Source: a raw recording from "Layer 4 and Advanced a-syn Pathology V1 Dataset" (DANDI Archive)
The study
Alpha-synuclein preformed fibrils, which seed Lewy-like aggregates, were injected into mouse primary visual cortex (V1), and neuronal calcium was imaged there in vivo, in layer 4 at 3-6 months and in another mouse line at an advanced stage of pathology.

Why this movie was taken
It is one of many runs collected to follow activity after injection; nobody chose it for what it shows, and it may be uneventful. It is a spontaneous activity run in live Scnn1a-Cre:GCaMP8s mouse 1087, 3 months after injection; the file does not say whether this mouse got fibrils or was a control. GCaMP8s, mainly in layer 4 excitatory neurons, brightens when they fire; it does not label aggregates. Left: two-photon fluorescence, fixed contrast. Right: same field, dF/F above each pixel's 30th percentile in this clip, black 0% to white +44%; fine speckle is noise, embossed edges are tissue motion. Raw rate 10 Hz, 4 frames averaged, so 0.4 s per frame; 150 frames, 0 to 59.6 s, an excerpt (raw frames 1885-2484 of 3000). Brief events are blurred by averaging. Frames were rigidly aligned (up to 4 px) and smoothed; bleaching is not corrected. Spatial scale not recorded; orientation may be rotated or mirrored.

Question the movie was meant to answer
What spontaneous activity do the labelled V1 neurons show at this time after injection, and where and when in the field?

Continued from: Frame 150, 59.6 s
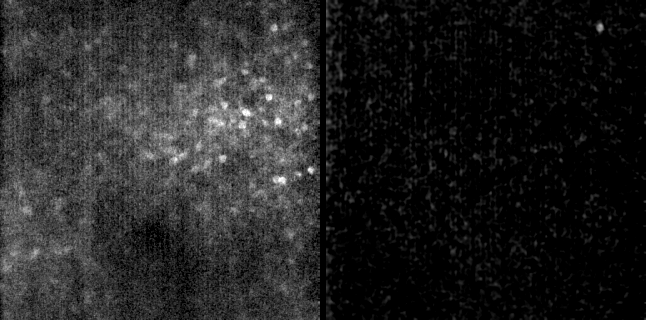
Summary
Layer 4 excitatory neurons receive thalamic and recurrent excitation, while inhibition usually keeps their firing sparse. Spiking admits calcium, GCaMP8s brightens, and the signal falls as calcium is cleared. Most neurons here stay near baseline for most of the minute. Firing comes as single-cell bursts and small, loosely coordinated events. A weak event peaks near 4.0 s and one cell bursts at 6.8 s. The broadest event grows from 9.6 s to about eighteen somata at 11.6 s, and its cells drop out separately; one of them bursts again at 18.0 s. Two cells fire at 23.6 s. Another starts at 30.8 s and keeps bursting to about 40 s. About seven are active at 37.2 s, and a smaller group by 44.0 s. The dense group's brightest soma fires repeatedly between about 39.6 and 49 s. Another neuron stays active from 50.0 to 51.2 s, and one beyond the group fires at 59.2 to 59.6 s. Field-wide brightening recurs throughout. Only some of it, clearest near 20.8 s and around 55.6 s, comes with tissue displacement, and haze alone produces no population burst.

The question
The movie answers it partly. Spontaneous somatic activity is sparse, with intermittent small-group events and no visible travelling wave. Most clear events lie in and around the dense group, but the sparse region takes part at 11.6, 31.2, 48.8 and 58.4 s. Uneven labelling or focus may create that bias. The 6.8, 23.6 and 59.2 s frames show isolated firing most cleanly, 52.0 s shows near silence, and 11.6, 37.2 and 44.0 s show grouped activity, the last with a small sideways jolt. Tissue movement, the fluctuating haze and 0.4 s averaging limit event rates and fine synchrony estimates. Without treatment identity, aggregate labelling or controls, no effect of alpha-synuclein can be inferred.

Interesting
1. The dense group's brightest soma fires in one long, fluctuating bout from about 39.6 to 44.4 s, then in separate bursts from 45.6 and at 48.4 s, nearly silent at 45.2 and 48.0 s. It could be strongly driven or intrinsically excitable; high expression may just make it easier to detect. I am fairly confident of the bursts, not their cause. Targeted patch recording and post hoc phospho-synuclein staining would test this.

2. The cell just beyond the dense group and its marginal partner are active together near 37 to 38 s and again at 44.0 s. They may share input or belong to an ensemble, but the partner also fires alone at 34.8 s and rises at 41.2 s while the other declines, and the other bursts without it at 46.8 s. Confidence in a link is low. Shuffle tests on all 3000 frames, then holographic stimulation of one cell, would help.

3. Field-wide haze often rises and falls within 0.4 s while few somata join. In most episodes resting somata keep their pattern and brighten roughly with the background, so depth shifts probably explain only a minority, such as 20.8 s. A field-wide change in light or calcium shared by most labelled structures would both fit, and this recording cannot separate them. A calcium-independent structural marker, laser-power monitoring, pupil and locomotion recording, and thalamic axon imaging could.

